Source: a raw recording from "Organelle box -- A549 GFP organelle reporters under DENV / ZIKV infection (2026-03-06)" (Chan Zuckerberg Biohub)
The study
Live human A549 lung adenocarcinoma cells, each well carrying one GFP-tagged organelle marker, were imaged in 3D every 6 h on a spinning-disk confocal in four conditions: two uninfected wells, one with Dengue virus and one with Zika virus. Filming began a few hours after virus was added to the infected wells; the dose is not given.

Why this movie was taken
It is one of many fields in a systematic collection and was not chosen for what it shows. It is an uninfected control, well B2. Left panel: GFP-tagged TOMM70, marking the mitochondrial outer membrane, as a maximum projection that may not span the cells' whole depth (gamma 0.7, fixed contrast; brightest parts can saturate). Right panel: label-free phase of the same field, one plane, reconstructed from brightfield. Scale 0.353 µm per pixel. Only 4 frames, at 0, 6, 12 and 18 h after the first, so cells can move, divide or detach unseen between frames. Nothing was corrected for bleaching, drift or focus. Virtual-stain nucleus and membrane channels exist but are not shown. Fields of one well may overlap and are not independent replicates.

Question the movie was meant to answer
Without virus, what do the mitochondrial marker and the cells look like over 18 h, and does either change, as a baseline for the infected wells?

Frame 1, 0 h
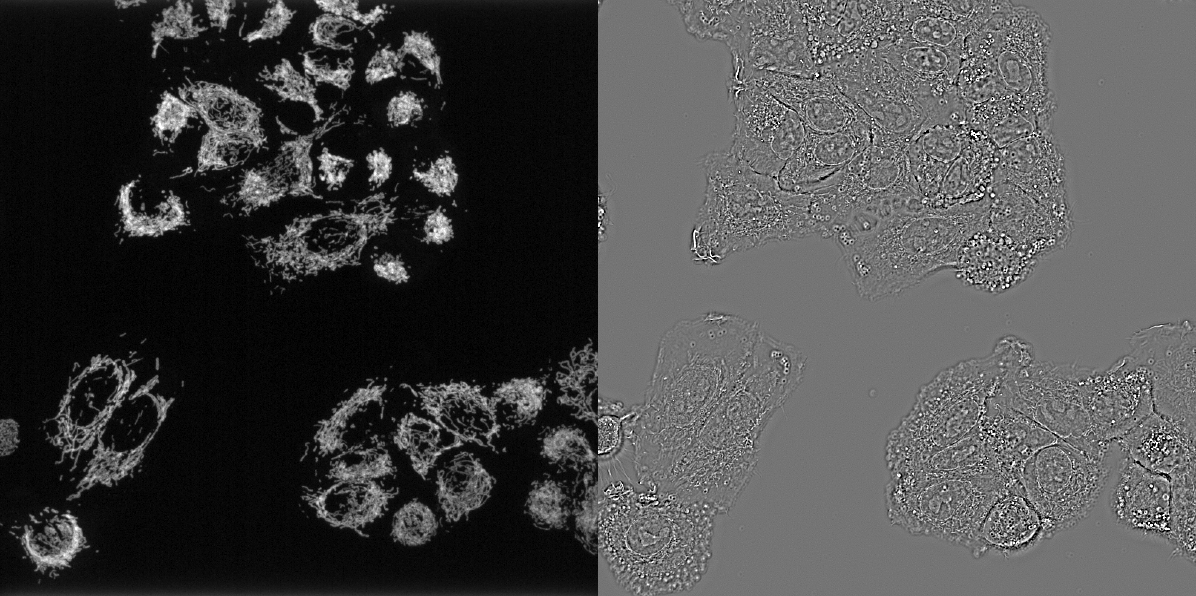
These A549 lung carcinoma cells are growing as adherent epithelial islands, with bare substrate between them into which they could still spread or divide. Each cell's mitochondria form a network that is normally transported along microtubules and constantly remodelled by fusion and fission. TOMM70, the tag used here, is an outer-membrane receptor that takes chaperone-bound precursor proteins into the import pathway; other work also links it to MAVS antiviral signalling [PMC7583919]. Its GFP signal therefore reports where mitochondria are and what shape they have, but not their membrane potential or respiration. Dengue is reported to impair mitochondrial fusion [PMC4696832] and Zika to fragment mitochondria in neural cells [PMC7785723], so this virus-free well shows how much the network varies by itself.

Most cells look viable and spread, with flat lamellae, visible nuclei and close contacts. In well-spread cells, long threads encircle the nucleus and thin out toward a periphery nearly free of mitochondria. Neighbours differ strongly: some pack mitochondria into dense clumps, and one at an island edge holds them in a crescent, probably beside its nucleus. Several of the compact cells are also rich in phase granules, possibly lipid droplets or other vesicles. Two cells are already rounded: one next to the isolated lower-left pair, tethered by retraction fibres and probably mitotic, and one domed cell at the lower edge of the lower-right island. In both, mitochondria fill a compact ball. Clumping and rounding thus occur without infection, probably reflecting cell thickness, shape or cycle stage, although overlap in projection makes thick cells look denser.

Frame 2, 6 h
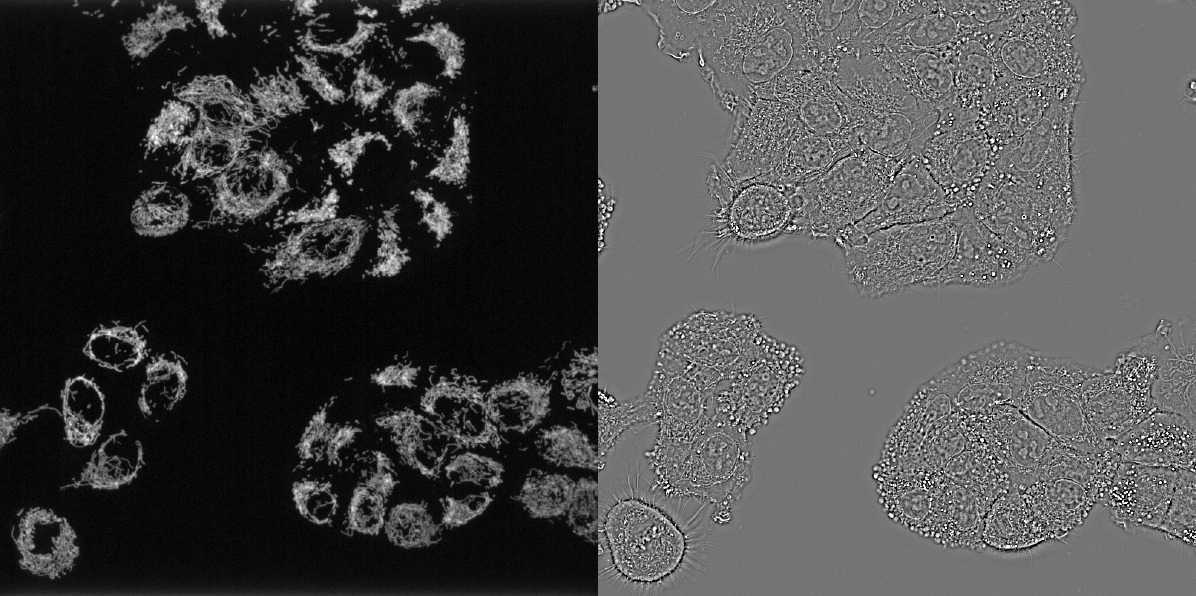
Cell division and changes in cell shape are probably what rearranged the mitochondria over these six hours. The isolated pair of large cells, with long threads around big nuclei, has been replaced by four smaller cells with smaller nuclei, most wrapped in tight perinuclear rings. Two unseen divisions are the simplest explanation, though cells could also have moved in. The fibre-tethered cell that was rounded beside the pair is no longer round; a flat cell there now sends a mitochondrial thread along a process toward the group. The lower-right island also appears to hold more cells, while its domed cell stays compact.

Two other cells, the granular one near the pair and one at the edge of the upper island near the earlier crescent, have rounded up while staying tethered by radiating retraction fibres, and neither shows a nuclear outline any longer. In the lower-left one a granular bar, most likely the metaphase plate, lies across a centre from which mitochondria are excluded, so this cell is very probably in mitosis. The other is less certain, because no chromosomes are resolved in it.

Some clumped cells in the upper island have flattened, and their mitochondria now spread into irregular patches with short pieces nearby, supporting shape as a cause of clumping. One granule-packed cell at the lower edge has lost most of its granules while its patch widened from about 110 to 210 µm². A large neighbour keeps its threaded network, so there is no uniform fragmentation. TOMM70 brightness within the network is only about 6% lower than at the start.

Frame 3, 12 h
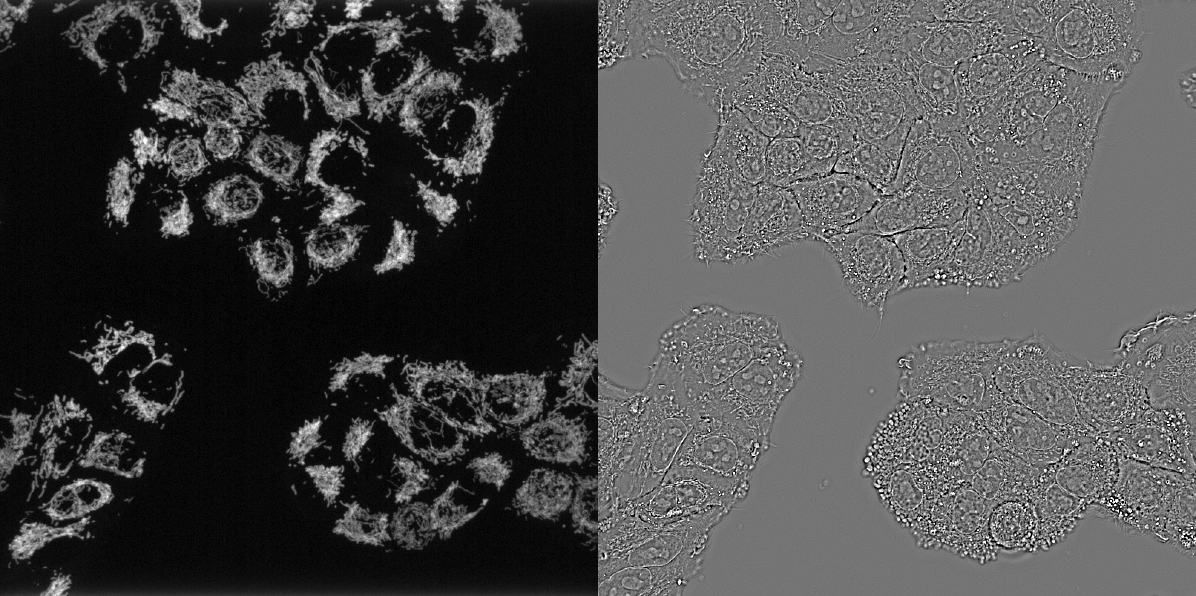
Division and re-spreading probably continue to set mitochondrial layout. Both cells that were rounded at 6 h are gone as such, and each place is now taken by at least two flat, attached cells or nuclei, with no visible debris. With the probable metaphase plate seen in one of them, this favours mitosis over death or simple retraction, although the six-hour gap hides the outcome. In the upper island, smaller cells with compact mitochondrial rings stand where large threaded cells were. Two lie near the former large cell at its lower edge and could be its daughters, but migration could also have placed them there.

The four cells of the lower-left group have spread and joined neighbours. Their tight rings have opened into one-sided arcs and patches; in the upper two, which lie side by side, the mitochondria face away from the shared border, so ring-like compaction is not a fixed state. At the right of the upper island two arcs now enclose a cluster of about three nuclei pressed directly together with hardly any mitochondria between them. This looks like one multinucleate cell, although tightly packed neighbours cannot be excluded. Other clumps persist.

The compact cell at the lower edge of the lower-right island is still domed, as it was at 0 and 6 h, with its mitochondria in a ball. Such persistence is too long for an ordinary mitosis, so it is better read as a thick, poorly spread cell, unless different cells occupied that spot in turn. TOMM70 brightness does not shift from 6 h, so growth and rearrangement continue without general network fragmentation.

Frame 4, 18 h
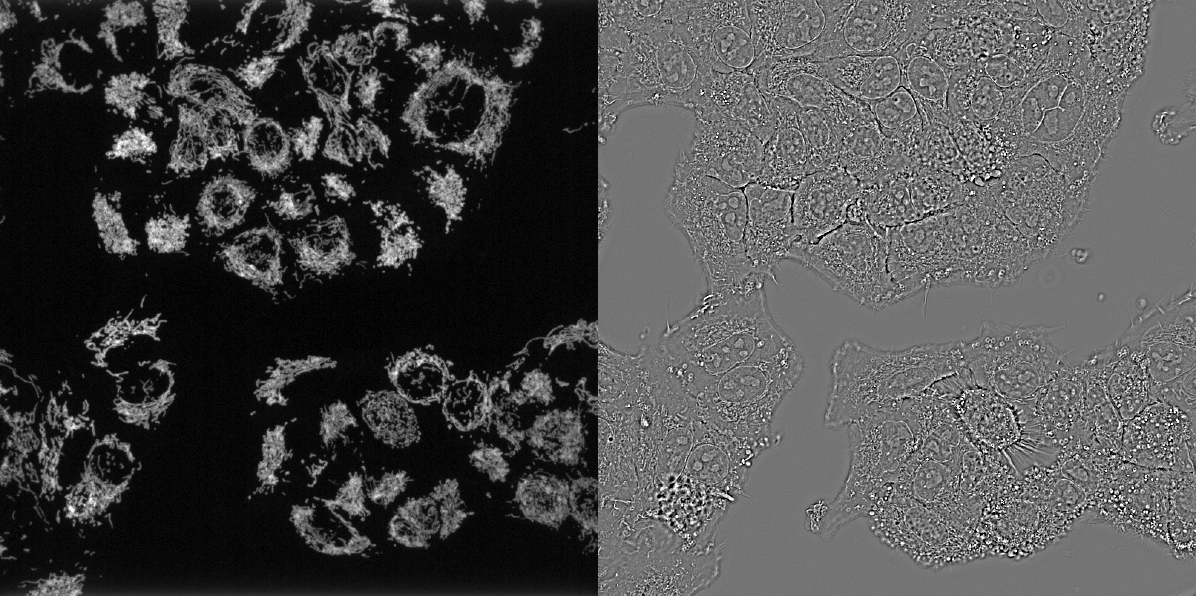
Spreading and cell turnover keep reshaping the mitochondrial networks. Cells now cover about 74% of the field, against 65% six hours ago. The lower-right island has pushed a broad, thin lamella into the gap, with mitochondria held back in an arc, and the upper and lower-left islands have made contact through a thin bridge of lamella almost free of mitochondria. Along the upper island's lower edge, compact perinuclear rings have become wider and looser (one from about 240 to 350 µm²), again consistent with re-spreading, while dense clumps persist nearby. At the right of that island the clustered nuclei now share one closed mitochondrial ring, with only fine threads in the clefts between them, which strengthens the reading of a single multinucleate cell. Giant multinucleate cells are known in tumour lines generally [PMC5923373].

The domed cell of the lower-right island has flattened; the two adjacent networks there now need not be daughters, since a neighbour already lay beside it. Another cell in that island has rounded up with radiating retraction fibres and no nuclear outline, and its mitochondria are scattered as short pieces across the cell body. Mitochondrial fission in mitosis is known from other work [PMC11977278], so mitosis is likely.

A lower-left cell, probably the compact ring-shaped one of 12 h, is now packed with large refractile vesicles, with no nucleus discernible among them. Its mitochondria still form a meshwork between the vesicles, so vacuolation is as likely as apoptotic blebbing, and death is not shown. TOMM70 brightness remains steady: this baseline is variable between cells, without field-wide network collapse.

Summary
These A549 cells keep outer-membrane import receptors, including TOMM70, on mitochondria that are continually moved and remodelled as the cells spread, compact and probably divide. At 0 h, threaded networks around nuclei coexisted with dense clumps, a crescent and two rounded cells. By 6 h, two large threaded cells at lower left had been replaced by four smaller cells, most with tight perinuclear rings, and two other cells had rounded up on retraction fibres, one with a probable metaphase plate. By 12 h, flat cells occupied those places, and the four cells' rings had opened into one-sided arcs and patches. By 18 h, the lower-right island had extended a thin lamella, the upper and lower-left islands had joined, and a rounded cell in the lower-right island held dispersed mitochondria. At the right of the upper island, arcs around a cluster of nuclei closed into one shared ring between 12 and 18 h, probably in a multinucleate cell.

Rounding does not always mean mitosis: one domed cell with a ball of mitochondria kept its place from 0 to 12 h. Nor do vesicles show death: the vesicle-packed cell at 18 h keeps a mitochondrial meshwork, and a granule-rich cell of 0 h had flattened and lost most granules by 6 h.

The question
The movie answers it partly. Without virus, TOMM70 marks threads, rings, arcs and clumps side by side in all four frames. Individual layouts change greatly, most clearly in the lower-left group from 0 to 6 to 12 h, but there is no field-wide fragmentation or collapse. Mean TOMM70 brightness within the network drops about 6% from 0 to 6 h and then holds within about 1%. Cell cover rises from about 55 to 74% of the field and network area from about 20 to 27%, so the network occupies a nearly constant share, 36 to 38%, of the covered area. An effect of infection would have to appear as a changed proportion of network forms, or slower filling of the substrate, rather than as the mere presence of clumped or perinuclear mitochondria. One field, six-hour gaps, uncorrected bleaching or focus, gamma-scaled display intensity and a projection that may miss part of the cell prevent firm division or death rates. TOMM70 does not show mitochondrial function.

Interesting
1. The rounded cell at 18 h has short mitochondrial pieces throughout its body, whereas the lower-left rounded cell at 6 h excludes mitochondria from a centre crossed by a probable metaphase plate. They may be at different mitotic stages, or the 18 h cell may be retracting. Confidence is moderate to high for the difference, moderate for mitosis at 6 h, low for the exact stages. Test with a chromosome marker at five-minute intervals, with and without DRP1 inhibition.

2. Some cells hold mitochondria in one-sided arcs or clumps in every frame, and in some neighbouring pairs, such as the lower-left one at 12 h, these face away from the shared border. This could reflect polarity during spreading, or sister cells: in other human cells mitochondria move toward the daughter-cell periphery at the end of mitosis [PMC4538849]. Incomplete projection could hide mitochondria elsewhere. Confidence is low to moderate. Test with full-depth stacks, nuclear and centrosome markers, lineage tracking and microtubule disruption.

3. One mitochondrial ring surrounds about three nuclei at 18 h. Failed division or cell fusion could produce this, or the cell could have been multinucleate already, since its nuclei lay close together at 6 h. Confidence is moderate that it is one cell, low about origin. Test with a membrane marker and dense time-lapse.

4. Vesicle- or granule-rich cells occur in all frames beside smoother neighbours, and some have compact mitochondria. The vesicles could be lipid droplets, lamellar-body-like organelles, vacuoles or surface blebs, marking a reversible state or stress. Confidence is high that cells differ, low about identity. Test with lipid, lysosome and caspase dyes, tracking the same cells.

